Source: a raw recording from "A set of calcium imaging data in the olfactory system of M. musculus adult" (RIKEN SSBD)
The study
The collection holds in vivo two-photon GCaMP recordings from sensory neurons, their axon terminals in glomeruli, and mitral/tufted cells of living adult mice, made to compare activity during nasal airflow and during odors at several dilutions.

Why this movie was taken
It is one trial of a series pairing benzaldehyde or valeraldehyde (1:100) with periodic or continuous airflow. This trial is labelled valeraldehyde 1:100, periodic airflow (one artificial sniff per 0.6 s); odor, dilution and airflow are inferred from file labels. The target is mitral/tufted cells, inferred to be dendrites in glomeruli; GCaMP variant not recorded. Both panels show the same 509 x 24 µm strip, 0.66 µm per displayed pixel. Top: fluorescence (gray, brighter when calcium rises), fixed contrast, lightly smoothed. Bottom: dF/F against the 47-52 s mean, 4 µm blur: black no change, red +30%, yellow +80%, white +150% or more, blue -25%, cyan -50%. There are 207 frames, 0.106 s apart, each the mean of 3 scans, covering 47.0-68.8 s of a 76 s recording. Odor onset was not recorded; about 54 s is inferred from other trials, and the end is unknown. No motion or bleaching correction, so drift can mimic change.

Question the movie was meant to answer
Does fluorescence in this strip change with the sniff cycle or around the odor period, and if so where, when and in which direction?

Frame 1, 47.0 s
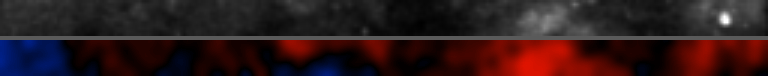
Mitral and tufted cells carry the olfactory bulb's output, and this strip probably crosses their apical dendritic tufts inside glomeruli. There, axons of sensory neurons that share one odorant receptor release glutamate onto the tufts, while periglomerular and short-axon cells shape or suppress the response. Depolarization and spiking let calcium into the dendrites, and GCaMP brightens; inhibition that lowers ongoing firing can dim it. In other work, olfactory sensory neurons also respond to the mechanical force of airflow, in about half of all glomeruli and to different degrees (PMC13116878), so sniffing alone can pace the bulb, and an odor can change the strength or timing of that rhythm. This trial asks how valeraldehyde acts on top of artificial sniffs every 0.6 s, about six frames per cycle.

The tissue is presumably still in its pre-odor state, about 7 s before the inferred onset. Resting GCaMP signal is low along most of the strip, with one diffuse brighter patch, plausibly a glomerular tuft, and a compact bright spot of uncertain identity. The patch sits roughly 20–30% above its own baseline mean, while the end farthest from the spot is about 10% below. Calcium is therefore uneven before odor, perhaps from airflow-driven or spontaneous activity, but one frame cannot separate a sniff phase from noise or drift.

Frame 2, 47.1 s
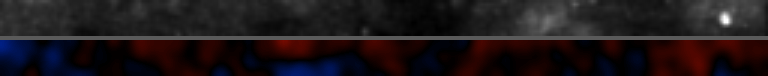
The putative glomerular tuft returns to its mean level within one frame, dropping from about 25% above it to nearly zero, while its diffuse fluorescence dims but stays visible. The mean is taken over many sniffs, so this is an average level of calcium and need not be the tuft's resting floor.

If the fall is physiological, the mitral/tufted dendrites may be between bursts of sensory input, clearing calcium through pumps and buffering. GCaMP signals usually take a few hundred milliseconds to decay in neurons; because neither the peak nor the floor of this fall is known yet, its speed is compatible with such clearance, though a small tissue shift or noise could contribute. The change is not a uniform dimming: the tissue around the compact spot stays slightly raised, and the far end is still below baseline, though less so. Whether this is a sniff-locked fall depends on its returning about every six frames.

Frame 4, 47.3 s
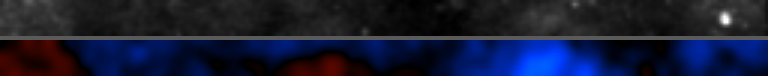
The tuft's mitral/tufted dendrites keep losing calcium signal, moving from near their mean to roughly 20% below it and then about 30% below. With the earlier drop, this makes a graded fall over about 0.3 s, half of an artificial sniff cycle, which is compatible with GCaMP decay after one brief calcium entry. The dendrites are probably in the gap between sniff-driven bursts, extruding calcium while sensory input is weak. Local inhibition could deepen the trough, but the baseline averages whole cycles, so a negative value does not by itself show inhibition.

Most other tissue dips slightly, while the far end and one small zone of the mid-strip rise weakly above their means, perhaps other glomeruli at a different phase. The compact spot keeps its place and brightness, arguing against a large sideways shift, though not against a small focus change. A rebound over the next 0.3 s would support sniff locking.

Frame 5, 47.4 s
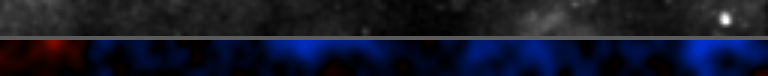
The tuft's mitral/tufted dendrites have probably stopped losing calcium and begun to regain it, as a new burst of sensory input would cause. Their signal climbs from about 30% below the mean to roughly 10% below, and their diffuse fluorescence brightens slightly. The turn comes about 0.3-0.4 s after the first frame's high, roughly when a 0.6 s sniff rhythm predicts it. A recovery within one frame fits renewed calcium entry, since indicator signals usually rise faster than they decay.

The rest of the strip does not follow. The mid-strip holds two adjoining zones: one that had risen slips back to about its mean, while the other falls to about 12% below. The tissue around the compact spot also sinks, and the far end stays slightly raised. Different glomeruli may lag one another, but these mid-strip changes are less than half the tuft's recovery and lie in dim tissue, where noise inflates fractional change. The tuft must still pass its mean and peak near 47.6 s to support sniff locking.

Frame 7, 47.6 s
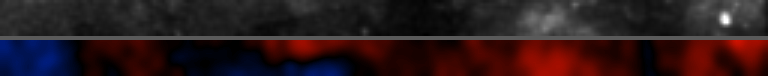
The tuft's mitral/tufted dendrites have received what is probably the next sniff-driven burst and are already clearing its calcium. Their signal jumped from about 10% below the mean to roughly 40% above it at 47.5 s, then fell to about 20% above by 47.6 s. The peak came slightly before the predicted 47.6 s, but the 47.0 s frame may have caught the previous transient already falling, so a 0.6 s period still fits. The rise spans about 55–60 µm at half its height, within the size range of a mouse glomerulus, as expected if the tufts share one sensory input.

Tissue around the compact spot climbs more slowly and is still rising, perhaps a glomerulus with a longer lag. The far end drops about 10% below its mean, opposite to the tuft as at 47.0 s; delayed input, lateral inhibition or cyclic tissue movement could explain this. In the mid-strip, one zone now rises to about 10% above its mean while its neighbour sinks slightly below. One completed cycle supports sniff locking but does not establish it.

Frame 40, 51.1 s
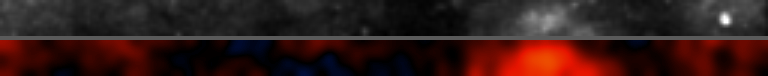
The tuft's mitral/tufted dendrites are still following the sniff rhythm, which supports sniff locking far better than one cycle could. Their signal falls from roughly 40% above the mean at 50.5 s to about 30% below at 50.9 s, then rebounds to about 40% above by 51.1 s. This peak comes 3.6 s after the 47.5 s peak, six 0.6 s sniffs later and of similar size, so the pre-odor state looks stable. The roughly 0.2 s rise and 0.4 s fall fit brief calcium entry followed by slower clearance.

Tissue around the compact spot lags by somewhat under 0.1 s, and the far end peaks at 50.9-51.0 s, during the tuft's trough, though its beat is less regular. The mid-strip's two adjoining zones peak almost half a cycle apart, sniff after sniff, so both carry a real rhythm. These may be neighbouring glomeruli with different receptor inputs or inhibition. The compact spot moves only 0.1-0.15 µm with the sniff, and a small fixed punctum beside the mid-strip does not pulse, so tissue movement probably explains little of this, though slight focus shifts remain possible.

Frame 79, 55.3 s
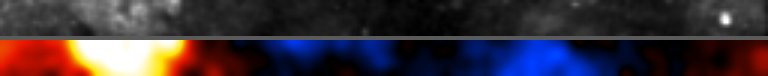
Valeraldehyde has probably reached the sensory neurons, and the bulb now shows a selective pattern of excitation and suppression. Near the far end, mitral/tufted dendrites that had swung only a few percent with each sniff jump to nearly 100% above their mean within one frame at 54.6 s, when a sniff-driven rise was due. Their signal reaches about 120-140% at 54.7-54.8 s, sags to about 40% at 55.0 s, then exceeds 150% in places by 55.3 s. They span roughly 75 µm, about one glomerulus, presumably one whose receptor binds the odor. The odor therefore seems to arrive in step with the sniffs, though one trough cannot show how fully calcium clears between them. A compact structure at the glomerulus's edge brightens distinctly only with the second burst.

The adjoining far-end tissue is excited too, peaking up to 70-80% above its mean at 55.0-55.1 s, during its neighbour's dip, so the two glomeruli keep opposite phases.

The original tuft reaches only about 25% at 54.6 s, then sinks to about 20-25% below by 55.3 s, when a rebound was due. The sniff itself was delivered, since the odor-responsive glomerulus and the tissue around the compact spot both rise then. One mid-strip zone also loses its peaks and stays about 10-15% below its mean. Short-axon cells release GABA and reach many glomeruli (PMC7304284), so lateral inhibition is plausible, though weaker sensory drive is possible. The opposite local changes argue against focus drift.

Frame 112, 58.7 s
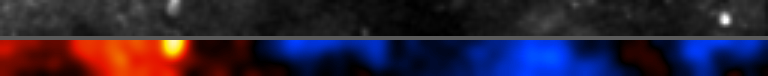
The odor-responsive glomerulus keeps producing large sniff-locked bursts, which suggests that valeraldehyde is still reaching it with each sniff. Its mitral/tufted dendrites climb from about 25-35% above the mean to over 150% in places within 0.2 s (58.3 s), then clear to about 40% by 58.7 s. Bursts since 54.6 s reach similar heights and calcium drains to about 20-40% between them, so there is little sign of adaptation. A compact, roughly 10 µm structure at its edge behaves differently: its level between bursts climbs from about 35% at 55.7 s to about 90% at 58.7 s, as expected if it clears calcium more slowly. In other work, juxtaglomerular cells beside an active glomerulus follow respiration much less than the glomerulus does (PMC3578271), so this may be such a cell, though a thick dendrite is possible.

The original tuft skipped only the 55.3 s beat. It resumed at 55.9 s on its pre-odor schedule, but its peaks are only about half their earlier height, near 20%, while its troughs still reach 25-30% below. The missed rebound was therefore temporary, but a weaker suppression of its peaks continues. Tissue around the compact spot also peaks lower, and its lag behind the tuft has largely gone. The far end still alternates, reaching about 40% at 58.6-58.7 s. Part of the mid-strip pulses weakly while staying below its mean throughout the cycle, at about 5-15%; it dropped abruptly at odor onset, which fits sustained inhibition better than bleaching.

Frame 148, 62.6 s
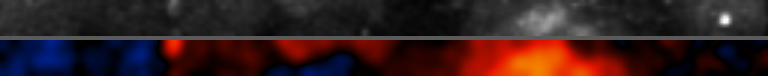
Valeraldehyde drive has probably ended, and its withdrawal silences some glomeruli and excites others before the airflow rhythm returns. The odor-responsive glomerulus gives its last large burst at 60.1 s, the tenth since 54.6 s. Its mitral/tufted dendrites clear to their mean by 60.8 s and then sit about 5-10% below on average. The compact structure at its edge, over 130% at the last burst, decays over about 1.7 s to roughly 25-35% and barely follows the sniff, consistent with slow clearance or continued firing.

The original tuft loses a whole beat, staying 35-40% below its mean from 60.7 to 61.2 s, its deepest and longest trough so far. It manages only about 10% at 61.4 s, then swings to 50-60% at 61.9 s and 62.6 s, above its pre-odor peaks. Tissue around the compact spot stays about 15-25% low for about 2 s and only starts to beat again at 62.6 s. The mid-strip zone suppressed during odor does the opposite, peaking at 25-30% at 60.8-60.9 s, more than twice its pre-odor height, and again at 61.4 s. Both mid-strip zones keep their sniff schedule, so the air pulses probably continued and the tuft's silence came from the circuit or its odor-modified input. Odor-inhibited neurons in the bulb can rebound above their earlier firing when odor ends (PMC3578271), which fits the mid-strip and perhaps the tuft's later overshoot. A new wave of inhibition could cover the tuft and spot tissue meanwhile, but afferent adaptation is not excluded.

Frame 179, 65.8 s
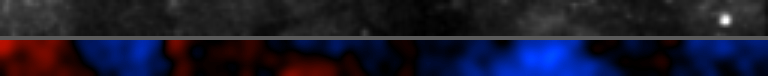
The bulb has largely returned to its airflow-driven state, with the odor's after-effects fading at different rates. The original tuft's mitral/tufted dendrites rise from about 30% below their mean to roughly 40-50% above within 0.2 s at 65.5 s, then clear to about 25-30% below by 65.8 s. The overshoot of 62.6 s has shrunk over about five sniffs to nearly the pre-odor height. This peak falls thirty 0.6 s sniffs after the one at 47.5 s, so odor changed the response's strength without lastingly resetting its timing.

Tissue around the compact spot recovered sniff by sniff, its peaks climbing from near the mean at 62.6 s to about 20% by 64.4 s. It again swings from about -15% to +20% and outlasts the tuft's peak by about 0.1 s, as before odor. The odor-responsive glomerulus regains its mean at 65.4-65.5 s and sinks about 10% below between sniffs. It already dipped 5-10% between sniffs before odor, so any remaining depression is only a few percent and could be drift. Its compact edge structure has fallen to about 10%, consistent with very slow calcium clearance. The far end and mid-strip zones keep their opposing phases.

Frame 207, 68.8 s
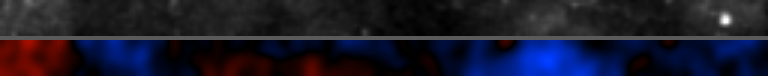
Sniff-paced activity carries the bulb to the end of the movie, with little odor effect left. The original tuft's mitral/tufted dendrites turn from about 30% below their mean at 68.3 s to roughly 40-50% above at 68.5 s, then clear to about 25% below by 68.8 s. This peak comes 35 sniffs after the one at 47.5 s and matches its pre-odor size. Brief calcium entry on each sniff, probably from mechanically driven sensory input, followed by slower clearance fits this asymmetry.

Tissue around the compact spot still peaks one frame later, while the far end is low at 68.5-68.6 s and recovers to about 10-15% above its mean by 68.8 s.

The odor-responsive glomerulus rises slightly above its mean with the tuft and drops 5-10% below between sniffs, nearly its pre-odor rhythm; its average is only a few percent lower, which mild inhibition, adaptation or drift could explain. Its edge structure is back at baseline. The mid-strip's adjoining opposite-phase zones remain. The small punctum beside them does not pulse with the sniff, so tissue movement probably contributes little there.

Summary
Mitral and tufted cells receive glutamate from sensory axons in glomeruli, and GCaMP reports the calcium this admits into their dendrites. From 47 s, one putative tuft followed the 0.6 s artificial sniff, rising for about 0.2 s to roughly 40% above its mean and clearing over 0.4 s to about 30% below. Airflow, probably sensed mechanically, can account for this: in a trial of the same odor with continuous airflow, this rhythm is absent before odor.

At 54.6 s, valeraldehyde apparently recruited another glomerulus. It gave ten sniff-paced bursts, the last at 60.1 s, most passing 150% in places, with calcium falling to about 20-50% between them and little adaptation. A compact edge structure instead accumulated calcium from burst to burst. Meanwhile the original tuft missed its 55.3 s beat and then ran at about half height, and part of the mid-strip stayed low. When odor drive ended, the tuft lost another beat (60.7-61.2 s) and then overshot to 50-60%, the mid-strip zone rebounded to 25-30%, and tissue around the compact spot stayed quiet for about 2 s. By 68.8 s the airflow rhythm was nearly as before odor.

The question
Yes, clearly for place, timing and direction, partly for cause. The original tuft follows the sniff: high at 47.0, 51.1 and 62.6 s, low at 47.3 and 68.8 s, its peaks staying on a 0.6 s schedule apart from the beats lost at 55.3 and 60.7 s. The far end, less regularly, tends to move oppositely. Around the odor, the glomerulus beside the far end rises from 54.6 to about 60.7 s in sniff-locked bursts, the far end itself rises at first, and the tuft's peaks and part of the mid-strip fall. A second trial of the same stimulus repeats these changes, including both lost beats. With continuous airflow, valeraldehyde instead raises the tuft by about 100% in pulses, so its weakening here depends on the airflow pattern. Unrecorded valve times and unmeasured sensory input leave odor timing and inhibition unproven; sniff-locked sideways movement was only 0.1-0.15 µm.

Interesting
1. Neighbouring regions keep near-opposite sniff phases before, during and after odor. Glomeruli may differ in input latency or inhibit one another. The pattern is fairly secure, its cause is not. Changing the sniff rate while imaging a calcium-insensitive marker would separate fixed delays from any remaining focus change.

2. The compact edge structure accumulates calcium over successive bursts, then decays over about 1.7 s and stays raised until about 65 s, while adjacent dendrites reach their mean by 60.8 s. It could be a juxtaglomerular cell, which in other work follows respiration less than its glomerulus (PMC3578271), or a thick dendrite. The slow decay is clear; slow clearance and continued firing are not separated. Sparse labelling with voltage imaging or recording would test this.

3. The original tuft loses a beat both early in odor and just after it, while other zones still rise with the sniff. Inhibition followed by rebound would fit, and some odor-inhibited bulb neurons do rebound after odor (PMC3578271). The lost beats are repeatable, but inhibition is only inferred. Sensory-axon imaging and silencing of short-axon cells would distinguish it from altered input.

